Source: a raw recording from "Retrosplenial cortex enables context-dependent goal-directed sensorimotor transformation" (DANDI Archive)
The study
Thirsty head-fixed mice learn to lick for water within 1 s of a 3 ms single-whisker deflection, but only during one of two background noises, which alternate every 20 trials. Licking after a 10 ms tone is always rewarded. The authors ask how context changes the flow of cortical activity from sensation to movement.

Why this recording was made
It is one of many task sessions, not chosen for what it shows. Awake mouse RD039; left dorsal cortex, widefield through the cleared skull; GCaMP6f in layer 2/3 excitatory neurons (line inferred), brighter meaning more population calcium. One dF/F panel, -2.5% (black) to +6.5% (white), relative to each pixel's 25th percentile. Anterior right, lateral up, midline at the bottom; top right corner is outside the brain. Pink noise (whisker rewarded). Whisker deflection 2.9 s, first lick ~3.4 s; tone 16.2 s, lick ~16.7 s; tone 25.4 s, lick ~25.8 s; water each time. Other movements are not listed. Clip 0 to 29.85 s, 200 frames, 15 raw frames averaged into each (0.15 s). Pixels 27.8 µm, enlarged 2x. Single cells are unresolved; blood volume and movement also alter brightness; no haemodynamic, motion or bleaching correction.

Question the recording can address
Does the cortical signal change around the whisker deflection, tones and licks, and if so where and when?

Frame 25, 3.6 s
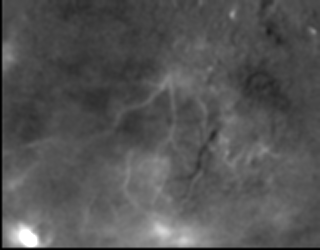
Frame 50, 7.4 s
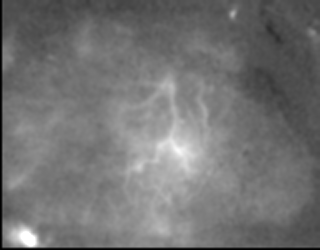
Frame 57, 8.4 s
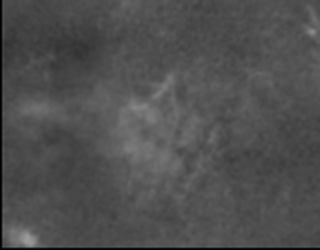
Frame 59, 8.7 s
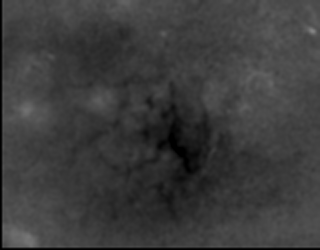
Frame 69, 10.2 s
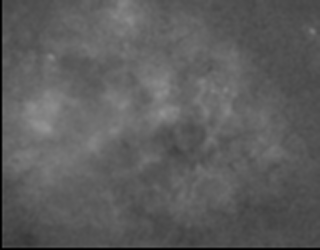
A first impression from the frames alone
A body or brain movement follows both touch and tone within a frame or two and precedes every lick. Seen: the posterior midline spot, the best available movement marker, brightens abruptly at about 3.0, 16.2 to 16.4 and 25.5 s. This is within roughly 0.2 s of the deflection or tone and about 0.3 to 0.5 s before the listed licks. Limb-trunk cortex rises at the same moments after both stimuli. Inference: the trained mouse may make a common orienting, startle-like or postural reaction before its tongue moves. Part of the apparent sensation-to-lick cortical flow would then be movement feedback or brain displacement shared by both modalities. With three trials, and similar jumps at 7.4 and 12.8 s, chance overlap is possible.

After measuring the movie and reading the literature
Image movement before the lick, probably jaw opening
On all three trials of this clip a bright spot and a twitch of the image follow the touch or tone and come before the tongue reaches the spout; the spot is probably blood-vessel or brain movement rather than brain activity, and jaw opening, which the paper times at about 0.1 s after touch, is the likeliest but untested cause.

A thirsty mouse that hears a tone or feels a whisker flick must open its jaw, push out its tongue and reach a spout. The event list records only the last step. The first reader noticed a bright posterior midline spot before that step on all three trials and suspected an orienting or startle reaction. What moved cannot be tested here: no video, no 100 Hz data.

The observation holds in this clip, 3 of 3 trials. In frames that end by the lick the spot rises 4.8-6.0% (p = 0.041, 0.009, 0.018), the non-brain corner changes and fine texture jitters after quiet pre-stimulus frames. The marker is not specific to cues: four of seven abrupt rises have no listed event. Limb-trunk cortex also steps up, but before the whisker stimulus it was already climbing.

In five other movies jitter strictly precedes the lick on 5 of 7 lick trials. Over all six it is 8 of 10, where random times give 2.5. It also follows 2 of 7 no-lick trials, so the lick/no-lick contrast is borderline (p = 0.052). RD048 fails on both trials: its jitter starts in the lick's own frame. In RD039's other session the tone found the image already jittering, but the spot still jumped, and it stayed absent on two no-lick trials.

The spot is probably not calcium. A GFP mouse brightens at the posterior corner and midline veins on both lick trials, though only 1 of 2 passes the strict pre-lick test. Vessel shape and non-brain flicker point the same way. Venous emptying, displacement and focus are not separated.

The likeliest cause is the lick starting. The paper puts jaw opening 103 ms after the whisker stimulus and spout contact near 0.37-0.39 s, which gives the ~0.3 s lead. Against it as the only cause, PB191's second trial jitters about 0.7 s before its lick, with the spot rising later, and RD051 jitters without licking. An additional startle or orienting reaction, known from other studies, remains open.

The mechanism is familiar. Licking and chewing are named among the strongest drivers of brain movement, and midline draining veins lose blood quickly when mice run. Extending that to this spot is inference. Averaging blurs timing by 0.15 s but would not create the pre-lick jumps.

The consequence is limited. The authors analyse the first 120 ms, largely before jaw opening, plot jaw and whisker movement, and report no sensory-evoked pattern in controls. In clips like this, midline brightening later than about 0.1 s after a cue should not be taken as pre-movement cortical flow without correction.

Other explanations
1. A separate orienting, startle or postural reaction common to touch and tone (the first reader's reading). For: corner movement in the frame holding the tone; PB191's early jitter; RD051's jitter without a lick; published sound- and touch-evoked movements (PMC9905016; PMC8747496). Against: no jitter on 3 of 4 unlicked deflections (same mouse 1, PB198 2); jaw opening already fits the delay here. About 25% as main cause; a mixture is quite possible. 0.15 s frames cannot split it from the jaw.
2. Calcium activity makes the spot. Against: GFP mouse, vessel shape, non-brain flicker. About 5-10% for the spot. The broader limb-trunk and retrosplenial rise is probably partly calcium (similar in RD048) but is uncorrected; calcium and movement are not separated.
3. Chance overlap with ongoing movement. 4 of 7 spot rises are unlisted and single events reach only p = 0.01-0.06, but joint p = 0.005 and the 8 of 10 count argue against. <5%.
4. Coil artefact. Tones do it too; 3 of 4 unlicked deflections lack it. <2%.
5. Processing. The 15-frame average blurs onset by up to 0.15 s but cannot bring a post-lick change into frames ending before the lick; event times are rounded to 0.1 s and sync was not checked. Percentile subtraction shifts levels, not timing. White clipping flattens only the peak. The excerpt holds 3 trials and was not chosen for this effect (caption). None would create a jump at one time on all three trials.

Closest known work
Nearest: PMC13313688 (opened): same task and data; jaw opening precedes spout contact by ~0.3 s. Differs: face kinematics, not the image marker. Left as new: only that the posterior midline spot and veins mark this interval in uncorrected clips, a minor technical point.
PMC12119086 (opened, passages): chewing and licking, with locomotion, named as strongest drivers of brain movement; GFP signal rises at locomotion onset through haemodynamic occlusion, with the superior sagittal sinus suspected to contribute more in ACC. Differs: two-photon, not this task.
PMC11931294 (opened, passages): locomotion causes a fast fall in haemoglobin in large midline draining and meningeal veins. Less blood would look brighter here. Differs: locomotion, intrinsic optical imaging.
PMC4181491 (opened): most dural vessels constrict during locomotion.
PMC9905016 (opened, passages): sounds evoke stereotyped small body movements that predict visual-cortex activity. Differs: passive sounds, electrophysiology.
PMC8747496 (opened, passages): touch and sound evoke attempted head movements in head-fixed mice. Differs: naive mice, mostly air puffs.
PMC8285666, PMC8324299, PMC6859494: abstract openings seen only.

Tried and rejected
My earlier count of 7 of 7 lick trials in other movies is withdrawn: its window could include the lick. The strict count is 5 of 7. My earlier claim that the GFP spot precedes both licks is narrowed to 1 of 2.
A check failed (import). Whole-map correlations with GFP (0.35-0.54) are weak evidence (unregistered, smooth); high-pass correlation with GFP is about 0, uninformative because vessels differ. High-pass correlation between this clip's trials and the same mouse's other tone is only 0.13-0.16 (sessions not registered). Fixed spot coordinates failed in RD048 and RD051 (different framing). Rigid displacement in pixels was not recovered from dF/F. Sub-frame order of corner, spot and limb-trunk is unresolvable. Searches for abdomen-driven brain motion found nothing relevant.

